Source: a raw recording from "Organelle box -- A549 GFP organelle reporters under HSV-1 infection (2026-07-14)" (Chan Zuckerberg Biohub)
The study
Live A549 human lung adenocarcinoma cells, each well carrying one of six GFP-tagged organelle markers, were left uninfected or infected with mCherry-tagged herpes simplex virus 1 (HSV-1) at MOI 3 and imaged every 3 h on a spinning-disk confocal.

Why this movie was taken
It is one of 32 infected fields (wells C4, D4) filmed with this marker, alongside 18 uninfected fields (wells A4, B4), so that organelle and cell appearance can be compared with and without virus. It was not chosen for what it shows and may be uneventful. Four panels show one field: top left, GFP-MAP1LC3B (autophagosome marker), maximum projection that may not span the whole cell depth; top right, label-free phase, one plane; bottom left, viral mCherry, which fills infected cells, one plane; bottom right, Hoechst (DNA), one plane. There are six frames, at 0, 3, 6, 9, 12 and 15 h after virus addition; 0.351 µm per pixel. Cells can move, divide or detach unseen between frames. Fluorescence is reduced in size, with fixed contrast and gamma 0.7; the brightest parts can saturate. Bleaching, drift and focus are uncorrected.

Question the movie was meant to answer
Do the MAP1LC3B signal, cell shape, nuclei and viral mCherry signal change over 15 h after virus addition, and if so, when and in which cells?

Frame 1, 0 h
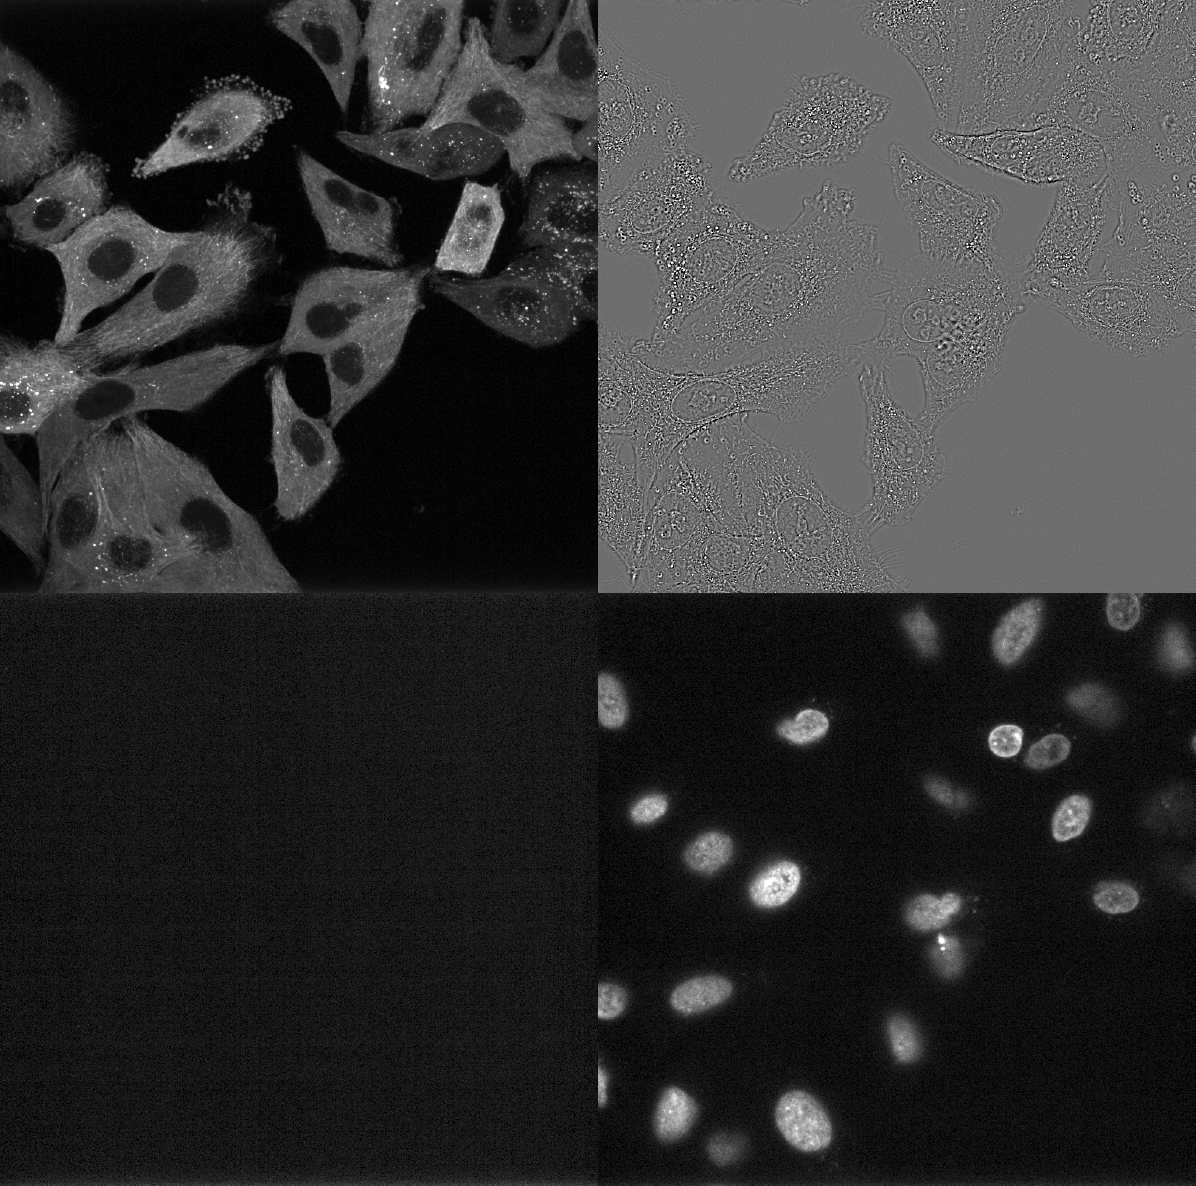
These A549 lung carcinoma cells are at the starting point of infection: HSV-1 has just been added, and no cell yet shows viral mCherry above background. That is expected, because the virus must enter, deliver its DNA to the nucleus and express the reporter before a cell can fill with it.

MAP1LC3B reports on autophagy. The unlipidated form is soluble, while the lipidated form sits on autophagosome membranes and appears as puncta until lysosomes degrade or recycle it. Puncta therefore reflect the balance of formation and clearance, not flux itself. In other work, HSV-1 restrains autophagy through ICP34.5, which binds Beclin 1, and Us11, which blocks PKR, so infection could push this signal either way.

At baseline, most cells hold GFP-MAP1LC3B diffusely in the cytoplasm, with darker nuclei and a faint fibrous texture that may reflect microtubule association. Puncta vary between neighbours: they crowd around the nucleus in a few cells but are sparse in most, probably reflecting differing basal autophagy. Most cells are flat and spread, bordering open substrate, with oval, finely textured nuclei. A few already look unusual, including one with a beaded, blebbed margin and one with a lobed nucleus, so such features cannot later be credited to virus automatically.

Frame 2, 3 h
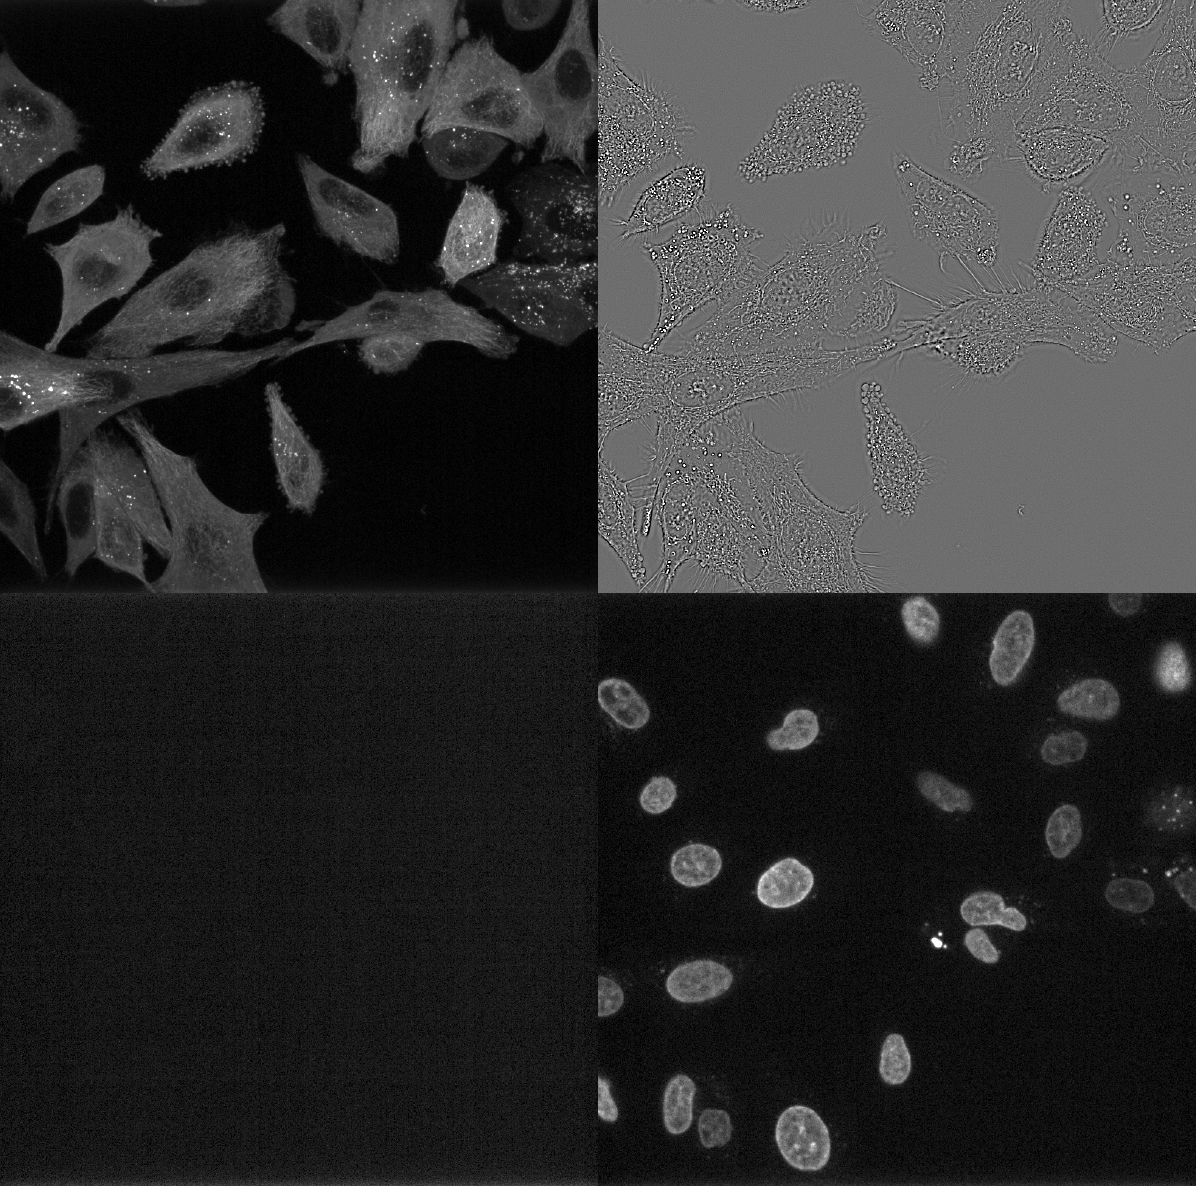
The cells have entered a contractile, less spread state before any of them shows viral mCherry: together they now cover about 47% of the field instead of 55%, while the number of nuclei is unchanged. Several have narrowed and pulled away from neighbours: the group at the lower left has split apart, and phase shows thin fibres spanning newly bared substrate, probably retraction fibres. In the upper-right group a once spindle-shaped cell has already rounded, and an isolated spindle-shaped cell has gained a beaded margin like the one seen at baseline. In uninfected fields of this experiment cells spread over the same interval, so early infection, perhaps acting on actomyosin tension and adhesion, explains this better than migration or ordinary handling. The missing reporter does not exclude viral entry.

MAP1LC3B puncta have become more conspicuous in some cells, including the bright compact cell, but not in all, so there is no uniform autophagy response. Nuclei look less dark in this marker in several cells, perhaps because thicker cytoplasm now overlies them in the projection; nuclear entry of MAP1LC3B is possible but less likely, since GFP-LC3 stayed out of HSV-1-infected nuclei in other work (PMC12294389). Nuclei stay intact, and their crisper Hoechst texture may only reflect focus.

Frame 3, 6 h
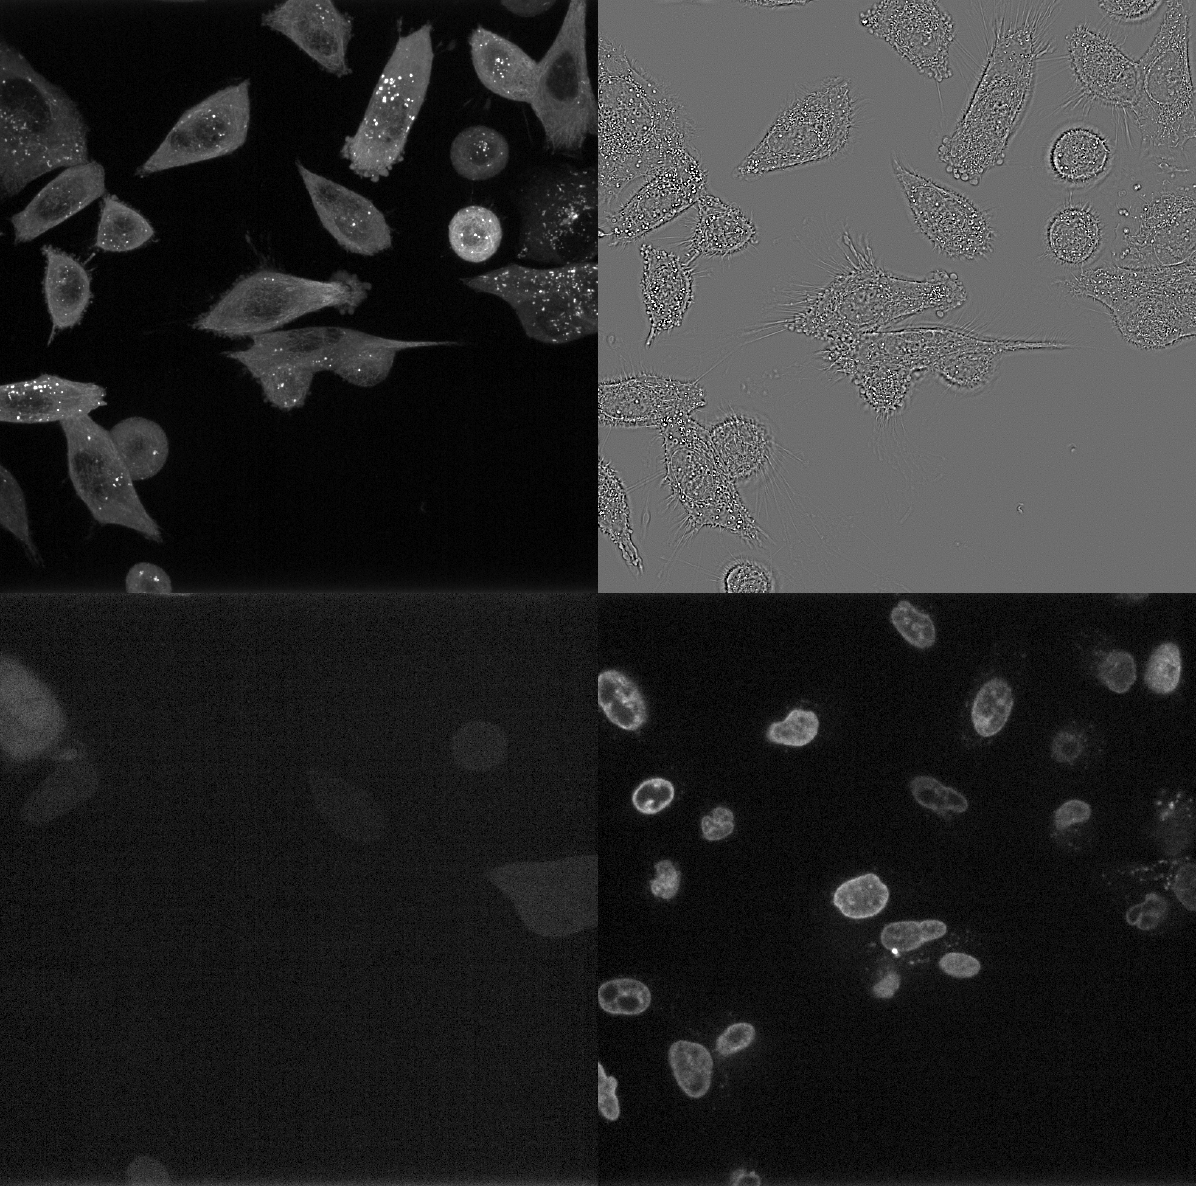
Viral gene expression has become detectable, but unevenly: mCherry now fills about six cells, most strongly the large one at the left edge, with the others much fainter. Differences in virus dose, entry time or host permissiveness could stagger this onset.

Contraction has spread further than the reporter. The cells' combined cover has dropped from 47% to 30% of the field while nuclei have barely declined in number, so they have mostly shrunk rather than been lost. Several are now rounded and many others narrowed, with retraction fibres around them, yet the compact MAP1LC3B-bright cell became a sphere without detectable mCherry. Early infection or stress could cause the rounding; mitosis is unlikely, because no rounded cell shows condensed chromosomes. One formerly beaded cell has smoothed, so beading can reverse.

Hoechst now outlines some nuclei as a rim with dark interiors, including mCherry-positive cells at both edges. In other work, HSV-1 replication compartments displace chromatin this way (PMC6832731); large nucleoli or focal plane may contribute.

MAP1LC3B puncta are prominent in both reporter-positive and reporter-negative cells, so they do not track mCherry. Retraction may crowd them together in projection, and flux remains unknown.

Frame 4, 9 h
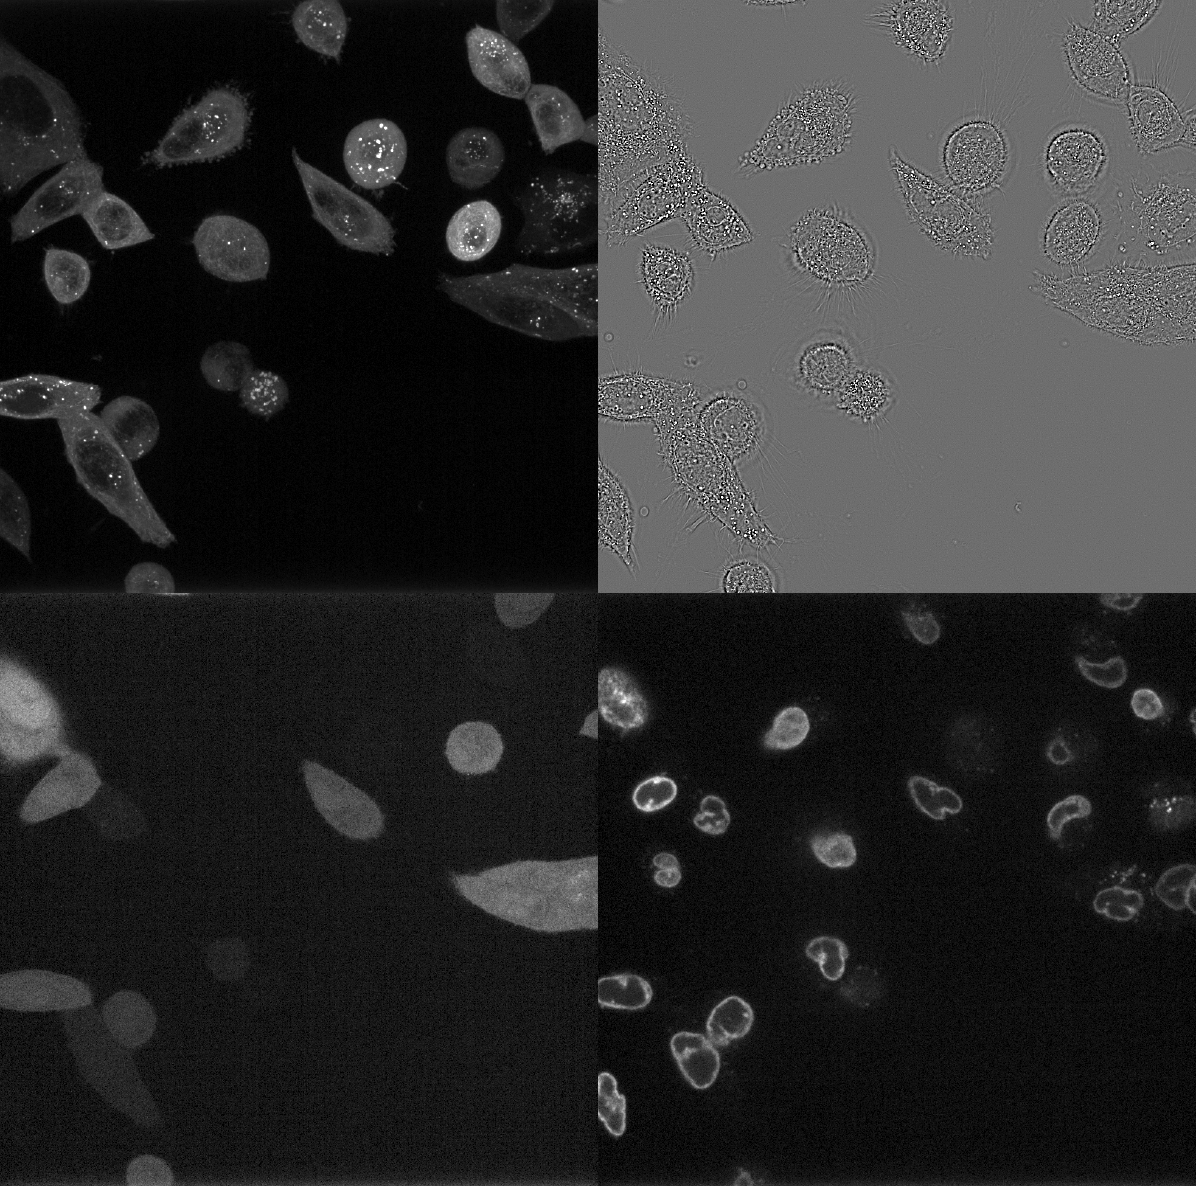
Viral gene expression is accelerating: cells faintly mCherry-positive at 6 h, such as the central spindle cell and its round neighbour, are now much brighter, and about twice as many cells are positive. In the large left-edge cell, mCherry looks strongest over the nucleus, through nuclear accumulation or greater thickness there.

Hoechst now marks a thin, often indented rim in many nuclei, consistent with replication compartments pushing chromatin outward. The compact MAP1LC3B-bright cell shows this without detectable mCherry, so the reporter may lag behind or miss infection. Its persistent rounding without visible condensed chromosomes makes mitosis unlikely.

Rounding continues: the tall beaded cell is now a sphere with large puncta, and the central three-nucleus cluster has become two round cells, its third cell perhaps detached or moved.

MAP1LC3B puncta have thinned in the strongly mCherry-positive cells at both edges, while several negative cells stay punctate. Viral restraint of autophagy could explain this, but so could faster clearance, and the positive lower-left cell keeps its puncta.

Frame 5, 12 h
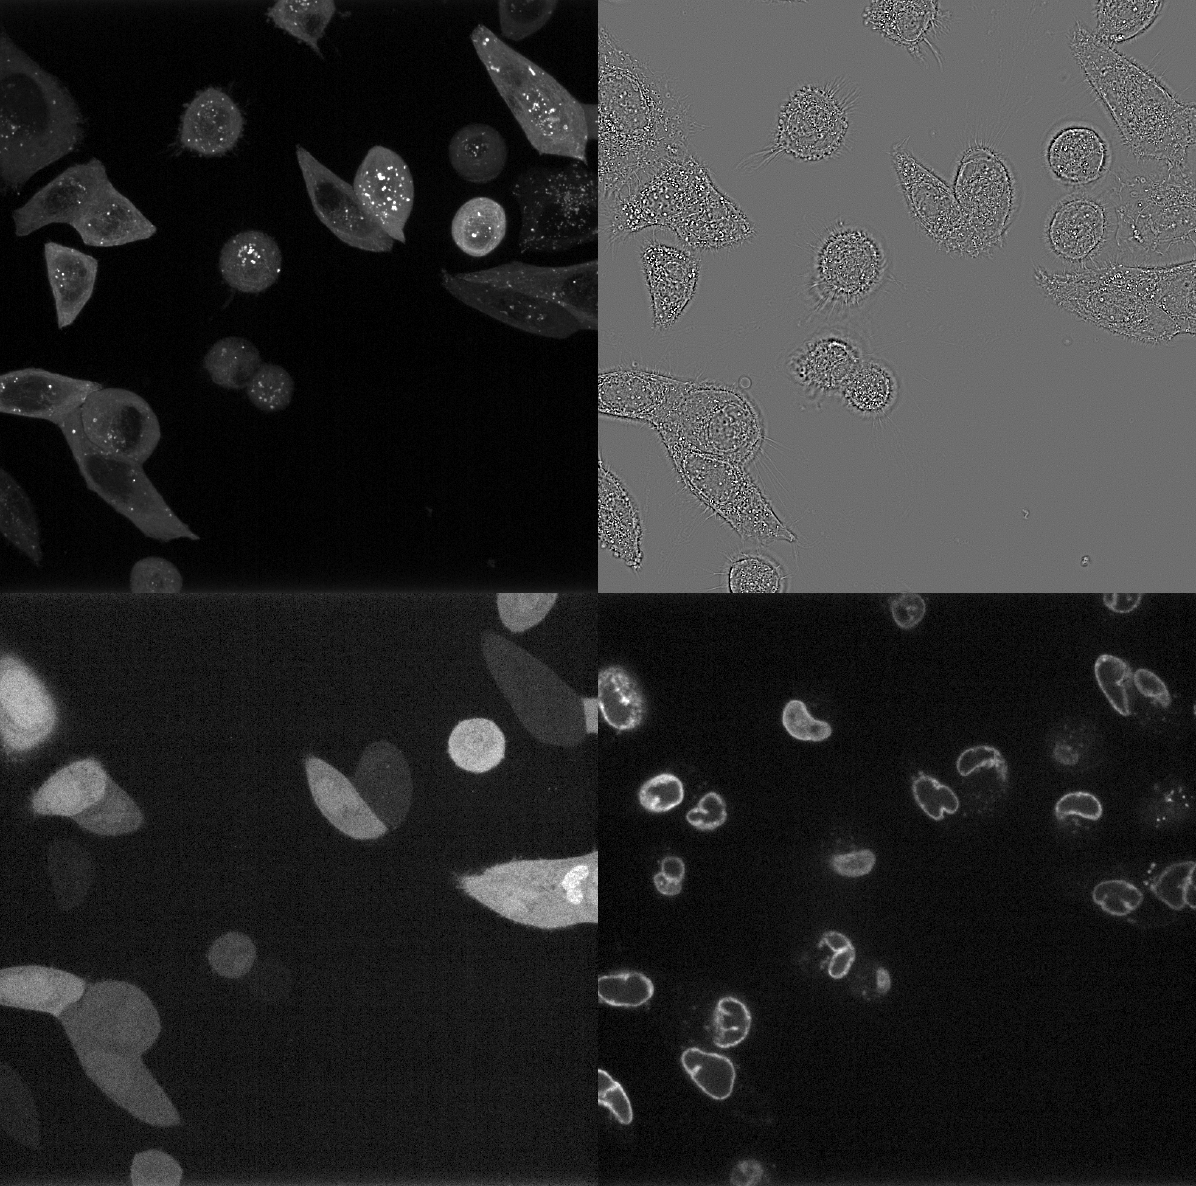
Viral gene expression is strengthening in cells already positive and starting in others, so infection remains staggered. The large-punctate neighbour of the central spindle cell is now clearly but weakly mCherry-positive, as is the small cell at the left. In the right-edge flat patch, mCherry now concentrates inside one of two rim-stained nuclei, in its Hoechst-poor interior, suggesting that the tagged product accumulates there, perhaps in replication compartments.

Rounding is reversible in some cells: the large-punctate sphere and the lower-left sphere have begun to re-spread against neighbours, while the beaded spindle cell has rounded without detectable mCherry. One of the paired round cells at the centre, mCherry-positive, is now blebbing. Sharp mCherry steps between touching cells argue against free cytoplasmic mixing there. At the upper right, however, two cells that only touched at 9 h now share one smooth outline, with two nuclei and equal mCherry from end to end. Fusion is the simplest reading, since HSV-1 glycoproteins can fuse cells, but tight overlap is not excluded.

MAP1LC3B puncta have thinned in the positive lower-left cells but remain large in newly positive ones. This fits late viral restraint or faster clearance. Meanwhile a still-negative round cell at the centre has gained large puncta. The compact negative cell keeps most of its puncta, though they are somewhat dimmer.

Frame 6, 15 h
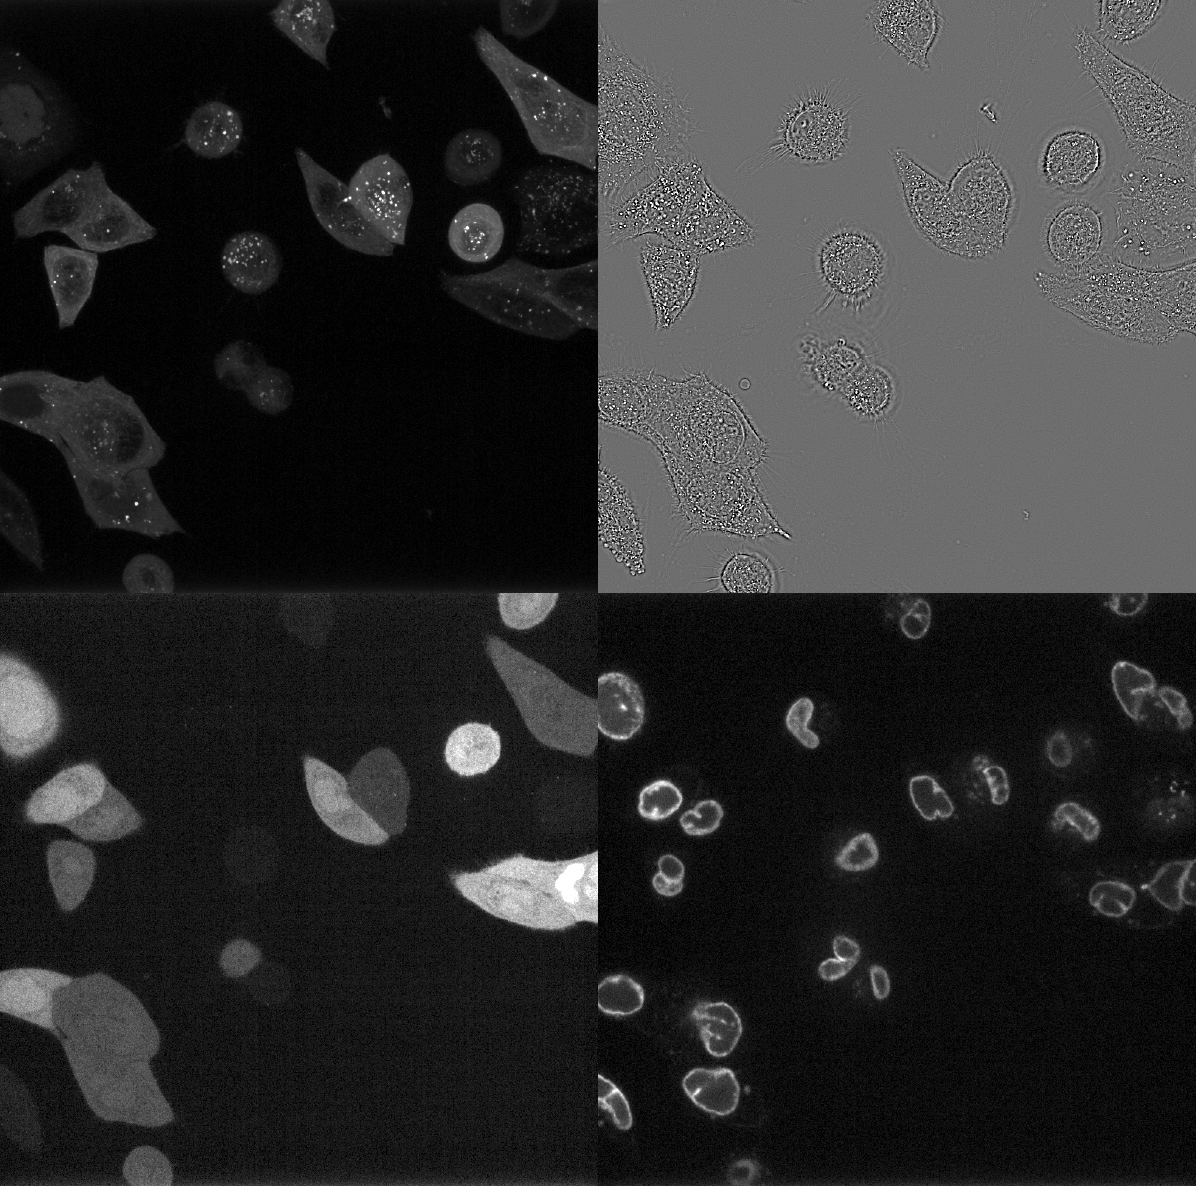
Viral gene expression is still spreading through the field, with no obvious wave of cell lysis. mCherry has risen in the small left cell and elongated upper-right cell, and it has become visible in the central sphere, the top cell and the dim, finely punctate cell at the right edge. In the central sphere, Hoechst has changed from a filled patch to a rim as the reporter appears, probably as replication compartments expand, although focus could contribute.

The left-edge cell has reorganised most. Its once-dark nucleus is now filled evenly with MAP1LC3B, about three times brighter than before, while its cytoplasm has lost more than half its signal and Hoechst has cleared to a rim around one large dark compartment. Bleed-through is unlikely, because nuclear mCherry was equally strong while that nucleus was still dark. Nuclear entry is likely, perhaps through an altered nuclear envelope.

MAP1LC3B puncta have thinned in the upper-right cell as mCherry rises, and dimmed in the positive large-punctate cell, consistent with viral restraint or faster clearance. The compact negative cell still has bright puncta, gathered near its centre.

Shape remains uncoupled from reporter: the lower-left cells have flattened, whereas the beaded cell stays rounded without detectable mCherry. The blebbing central cell has shrunk further, suggesting injury, but its nuclear rims persist, so death is unproven.

